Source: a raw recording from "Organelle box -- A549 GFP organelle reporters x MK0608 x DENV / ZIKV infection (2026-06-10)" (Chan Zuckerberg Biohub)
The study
Live A549 human lung adenocarcinoma cells carrying one GFP organelle marker and one mCherry virus reporter are filmed with or without dengue or Zika virus, and with MK-0608 (an inhibitor of viral genome replication) or its solvent DMSO.

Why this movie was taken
It is one of 16 fields of well C4, Zika virus with DMSO; the same marker was also filmed in Zika plus 30 µM MK-0608 and in uninfected wells with either treatment. Nobody chose it for what it shows. Top left: GFP-SEC61B (endoplasmic reticulum), maximum projection that may not span the whole cell depth. Top right: label-free phase, one plane. Bottom left: mCherry pAL17, a Zika translocation sensor; from general knowledge, such sensors are anchored in the endoplasmic reticulum and enter the nucleus once cut by the viral protease. Bottom right: merge, GFP green, mCherry magenta. Four frames, at 0, 6, 12 and 18 h after the first; filming began a few hours after virus was added, exact delay and dose not given. Scale 0.352 µm per pixel. Gamma 0.7, fixed contrast; bright parts can saturate. No bleaching, drift or focus correction. Cells can move, divide or detach unseen between frames.

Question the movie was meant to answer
Do the distribution of the Zika sensor, the endoplasmic reticulum marker and the cells' shape change over 18 h in virus-exposed, vehicle-treated cells, and if so when and in which cells?

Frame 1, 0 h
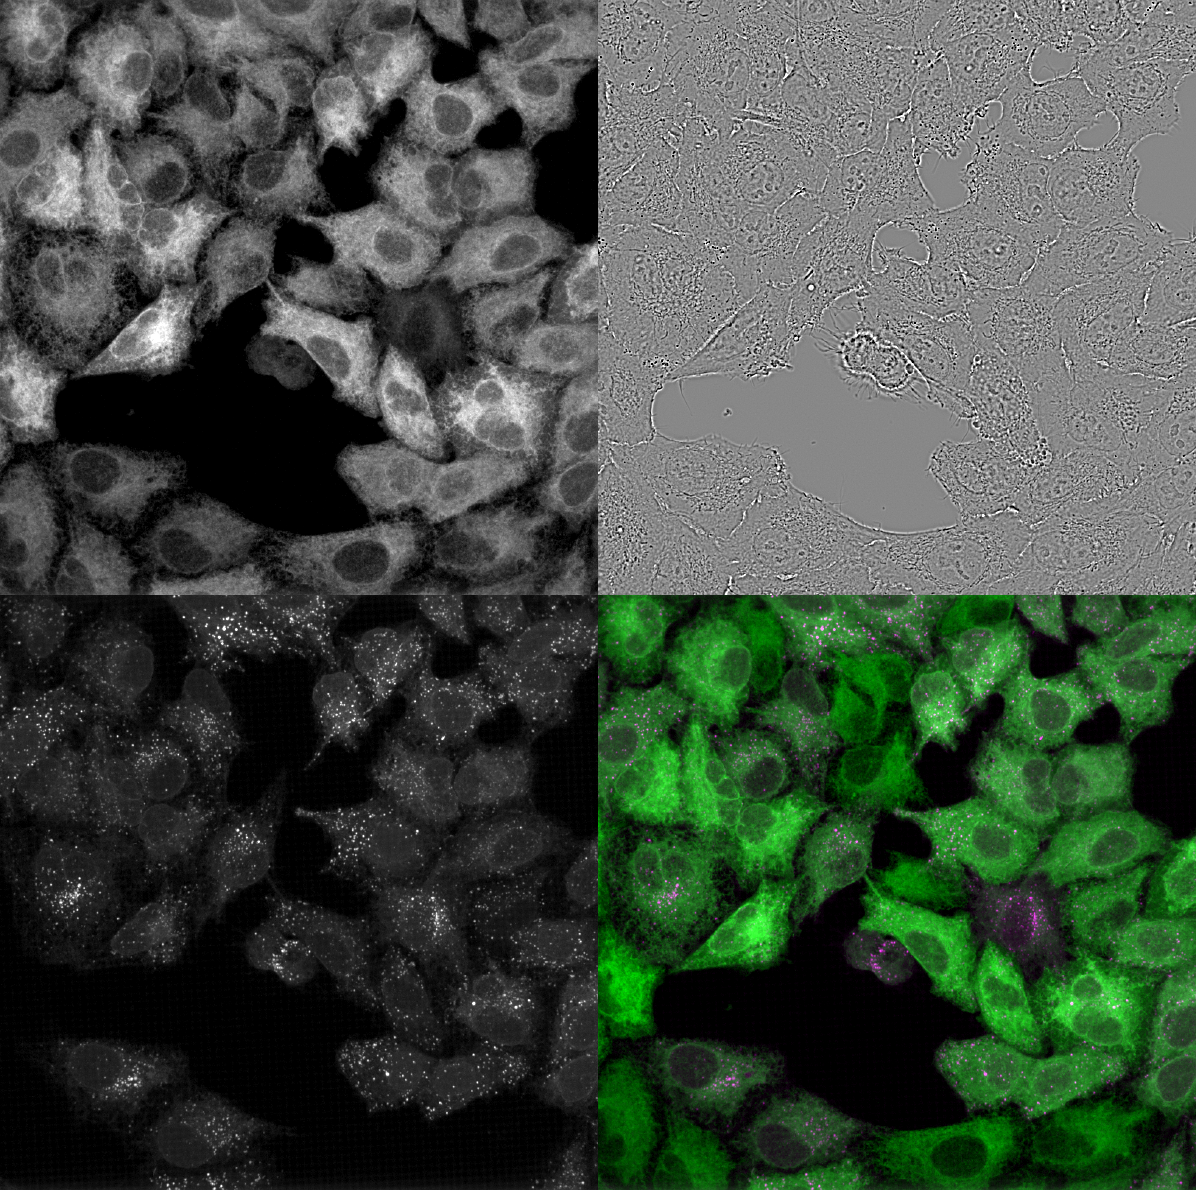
These A549 cells are keeping a normal-looking endoplasmic reticulum (ER), the membrane on which Zika translates its polyprotein and, as known from other work, remodels pockets for genome replication. SEC61B, a subunit of the translocon that passes new proteins into the ER, marks a lacy network reaching the cell edges and a thin rim of nuclear envelope around dark nuclei. Most nuclei are oval, but a few cells already have lobed or multiple nuclei without any dense ER beside them, as uninfected cells of this line also do.

The pAL17 sensor should stay tethered to this membrane until the viral NS2B-NS3 protease cuts it and its mCherry part enters the nucleus. With only DMSO present, replication is unrestrained, so the movie tests when, and in which cells, that switch occurs and whether ER and shape follow.

For now, most sensor-expressing cells hold a faint reticular and nuclear-rim signal plus bright cytoplasmic puncta, probably sensor in lysosomes or aggregates. No nucleus is clearly filled, so protease activity is not yet evident; early infection remains possible. Several cells carry almost no sensor and cannot report, while a flat cell and a rounded pair near the largest gap carry sensor but little SEC61B, showing uneven expression of both constructs.

The cells are flat and in contact around a few open gaps. The rounded, two-lobed pair, held by retraction fibres at the largest gap, is probably finishing division, though early detachment could look similar.

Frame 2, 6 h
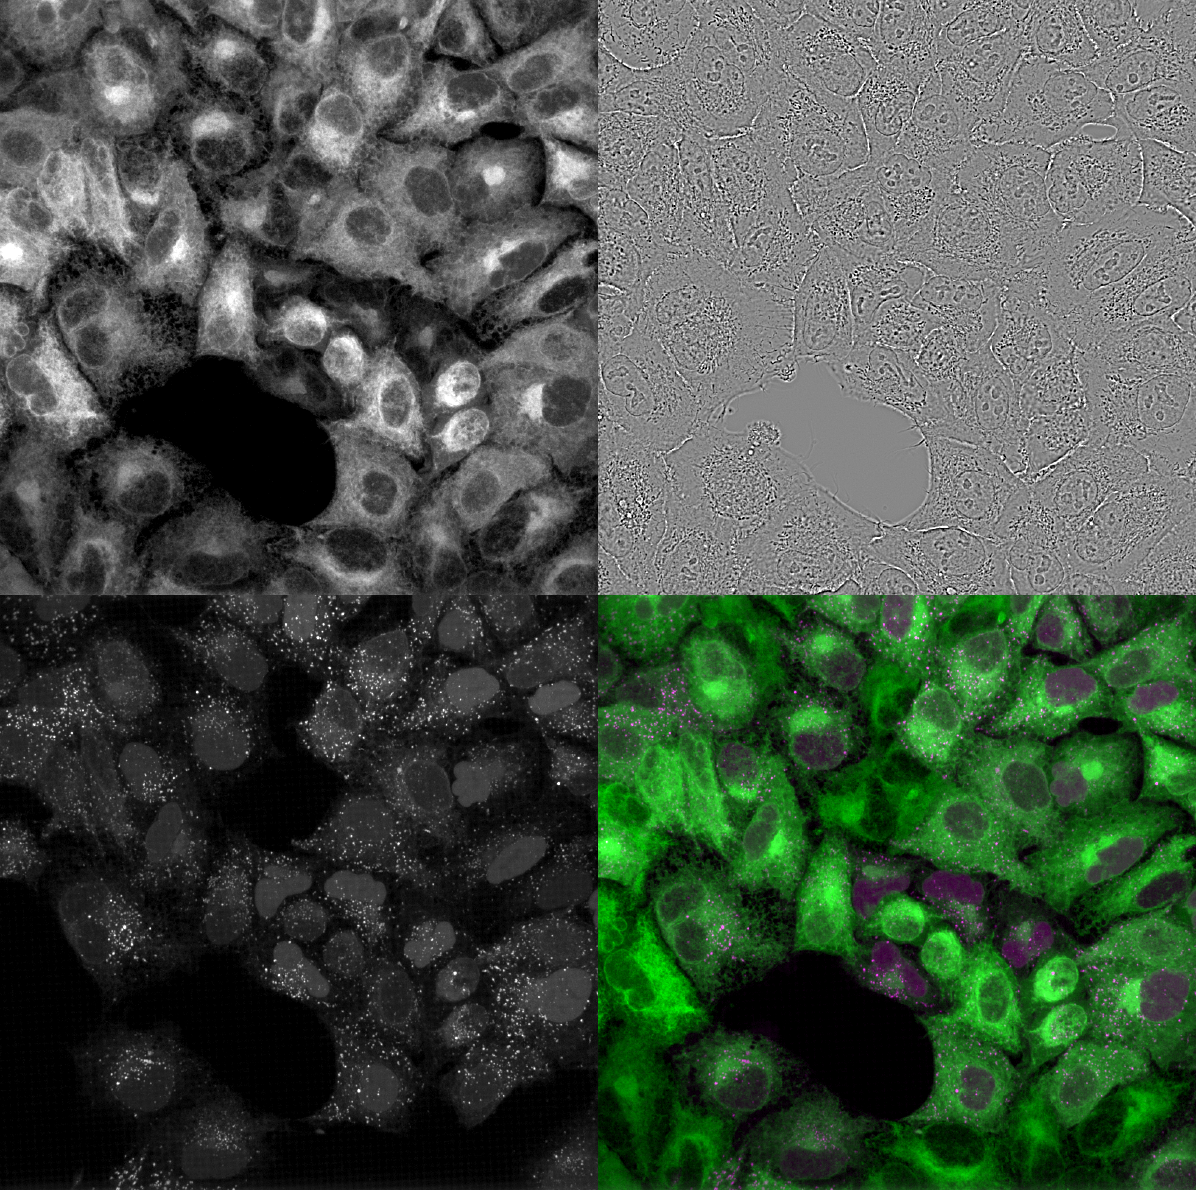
Zika protease now appears active in the first of these cells: the mCherry of pAL17 evenly fills about a dozen nuclei, whereas nuclei were dim at 0 h, as expected if NS2B-NS3 has cut it from its ER anchor. The switch is asynchronous and still a minority event, since most neighbouring nuclei remain dim or only slightly raised. Puncta persist, suggesting a sensor pool that is not released.

The ER is reorganising over the same interval, in more cells than have a clearly filled nucleus. SEC61B gathers into dense masses beside the nucleus, and several nuclei are dented or lobed around them. In other work on A549 cells, Zika replication vesicles and modified ER gather on one side of the nucleus at the microtubule-organising centre (PMC13288479); these masses fit that, though SEC61B does not mark replication itself. Some cells with almost no sensor also have such masses, so they are probably infected but unable to report; a few sensor-positive cells have a mass with only weak nuclear signal. Six-hour sampling cannot order the two changes.

The cells remain flat and have spread to close most small gaps and shrink the largest, so shape shows little damage. Small, compact, SEC61B-bright pairs are probably recent daughters.

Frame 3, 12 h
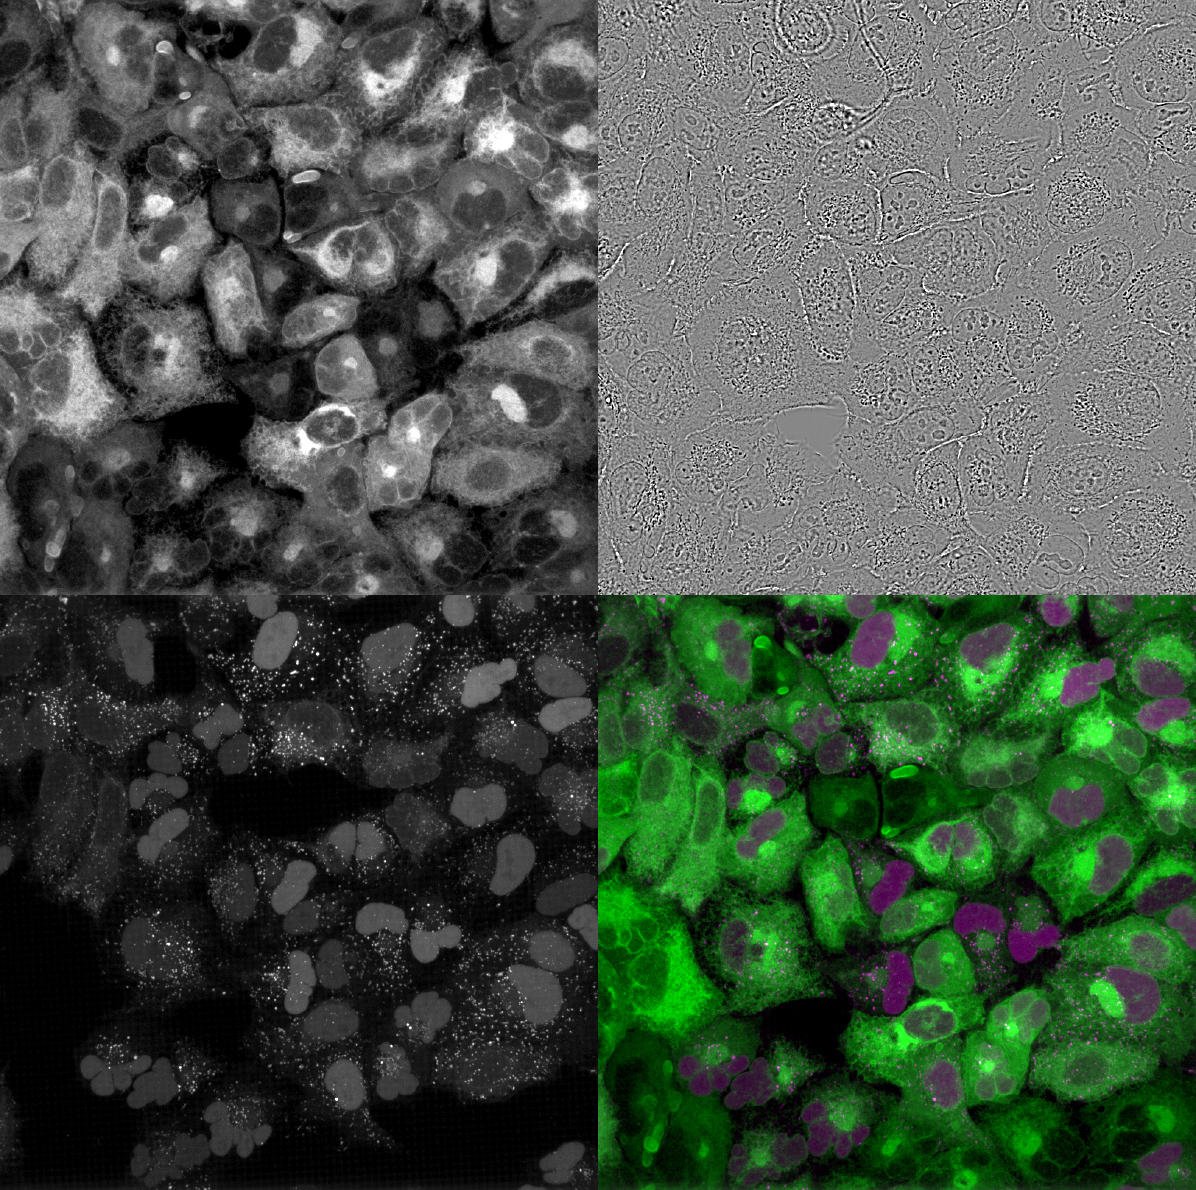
Most sensor-expressing cells have now switched: over these six hours the number of clearly filled nuclei more than doubles, making this the main wave of Zika protease activity. mCherry released from pAL17 fills nuclei more brightly than at 6 h, while the faint reticular sensor around them fades, as continued cleavage and import would produce by emptying the ER pool. Infection remains asynchronous, because an adjoining group of cells still has dim nuclei and an evenly lacy ER.

The ER has condensed further. SEC61B forms compact masses beside or within a hollow of the nucleus, probably membranes gathered around replication sites. Nuclei curve around these masses, and several are now rosettes of lobes, each rimmed by SEC61B. In other A549 work, Zika replication vesicles gather at the microtubule-organising centre, with microtubule and vimentin cages (PMC13288479), so cytoskeletal forces may be shaping the nuclei. Failed mitosis could also leave multilobed nuclei, and one sensor-poor cell has a lobed nucleus in lacy ER without a compact mass, so lobing need not follow a mass. Sensor-poor cells share the masses, so these do not depend on the sensor. Smooth oval or rod-shaped bodies rimmed by SEC61B, scarcely seen at 6 h, have also appeared, several in sensor-poor cells.

Most cells remain flat and attached, and have nearly closed the large gap. A few rounded cells could be dividing or dying, so ER and nuclear remodelling precede any general detachment.

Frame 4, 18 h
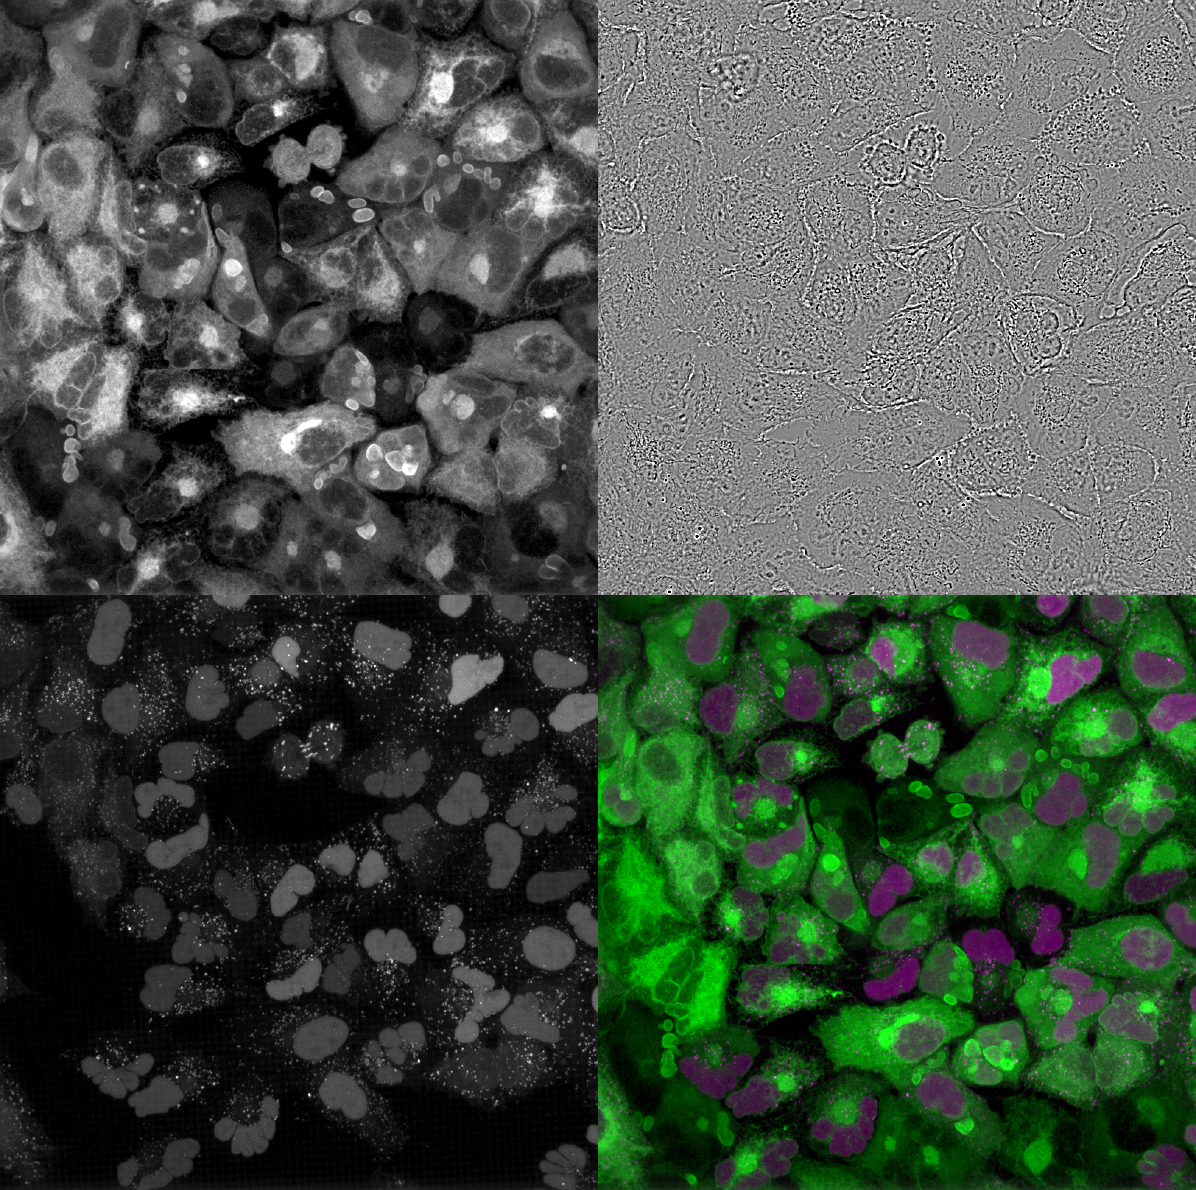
Zika protease keeps working on a shrinking supply of anchored sensor. mCherry cut from pAL17 fills nearly all clearly sensor-expressing nuclei; nuclei already filled at 12 h are only modestly brighter, by about 15% in the middle of the group, while the diffuse sensor around them has dropped by roughly 40%. The slower nuclear gain therefore probably reflects an ER pool that is running out. In the lagging group, one cell keeps an oval, dim nucleus and lacy ER; others have dim, lobed nuclei without a compact mass. At the group's edge, another has a compact mass and a filled, lobed nucleus, consistent with later infection.

The ER's newest change is a rise in smooth, oval SEC61B-rimmed bodies several micrometres long, some chained near cell edges and others clustered inside one compact cell. They lack obvious mCherry and also occur in sensor-poor cells. They are probably stacked or swollen ER. Overexpressed ER membrane proteins can stack ER elsewhere (PMC8430881), but uninfected fields with the same SEC61B reporter showed no such bodies, so infection probably contributes.

A blebbing pair joined by a narrow neck is probably in cytokinesis, though its infection state is unclear. Most other cells stay attached, so extensive nuclear and ER distortion still has not produced widespread cell loss by 18 h.

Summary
Zika translates its polyprotein on the ER, where its NS2B-NS3 protease can cut pAL17 from its membrane anchor and let mCherry enter the nucleus. At 0 h most cells had a lacy SEC61B network and no clearly filled nucleus; sensor was faintly reticular with bright puncta. By 6 h about a dozen sensor-expressing nuclei had filled, and SEC61B had gathered into masses beside dented nuclei in more cells than that. The main wave came by 12 h: most sensor-expressing nuclei were filled, the reticular sensor was fading, the masses were compact, and several nuclei were lobed rosettes around them. By 18 h nearly all clearly sensor-expressing nuclei were filled, modestly brighter than at 12 h, with the diffuse cytoplasmic sensor down by roughly 40%, so the anchored pool was probably running out. A few lagging cells kept dim nuclei and lacy ER. Smooth SEC61B-rimmed bodies, scarcely seen before 12 h, were more numerous. The sheet nearly closed its gaps and stayed mostly attached. The masses are probably virus-remodelled membrane, but neither reporter marks replication itself.

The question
Yes for the sensor and the ER; outer cell shape changes little beyond spreading, crowding and a few rounded cells. The ER condenses in many cells between 0 and 6 h. The sensor fills the first nuclei by 6 h, most by 12 h, and nearly all in expressing cells by 18 h. The changes are asynchronous, and sensor-poor cells can show the ER masses but cannot report protease. Nuclear shape changes strongly from 6 to 18 h, although a few nuclei were already lobed at 0 h. Six-hour gaps cannot order sensor and ER changes within a cell. Another field of this well behaved alike. Two uninfected fields, one with each treatment, showed no comparable rise in sensor filling and no comparable ER masses. A Zika field with MK-0608 showed filled nuclei and masses in fewer cells. This supports infection as the cause and replication as an amplifier, but from few fields and one well per condition.

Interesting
1. Nuclei form lobed rosettes around a central ER mass (12 and 18 h). Forces gathering replication membrane at the microtubule-organising centre may deform them; failed mitosis is an alternative. Lobed nuclei without a mass also occur here, at 0 h and in lagging cells, and in uninfected cells, so only the mass-centred rosette looks infection-linked and its cause is uncertain. Film every 10 minutes with DNA and microtubule labels, and test dynein inhibition.

2. Oval SEC61B-rimmed bodies accumulate, including in sensor-poor cells, and recur in another infected field but not in the uninfected ones examined. They could be stacked or swollen ER that needs infection, perhaps helped by SEC61B overexpression. Their rise is fairly clear, their identity unknown. Use correlative electron microscopy and endogenous SEC61B staining.

3. Several SEC61B-poor cells near the gap have some of the clearest filled nuclei at 6 h. They might be infected earlier, carry more sensor, or be related cells, some perhaps daughters of the rounded pair there; low SEC61B was already present in a few sensor-positive cells at 0 h, so infection need not have caused it. Confidence is low, from few cells. Track cells across all 16 fields, normalise nuclear signal to total sensor, and stain viral RNA.

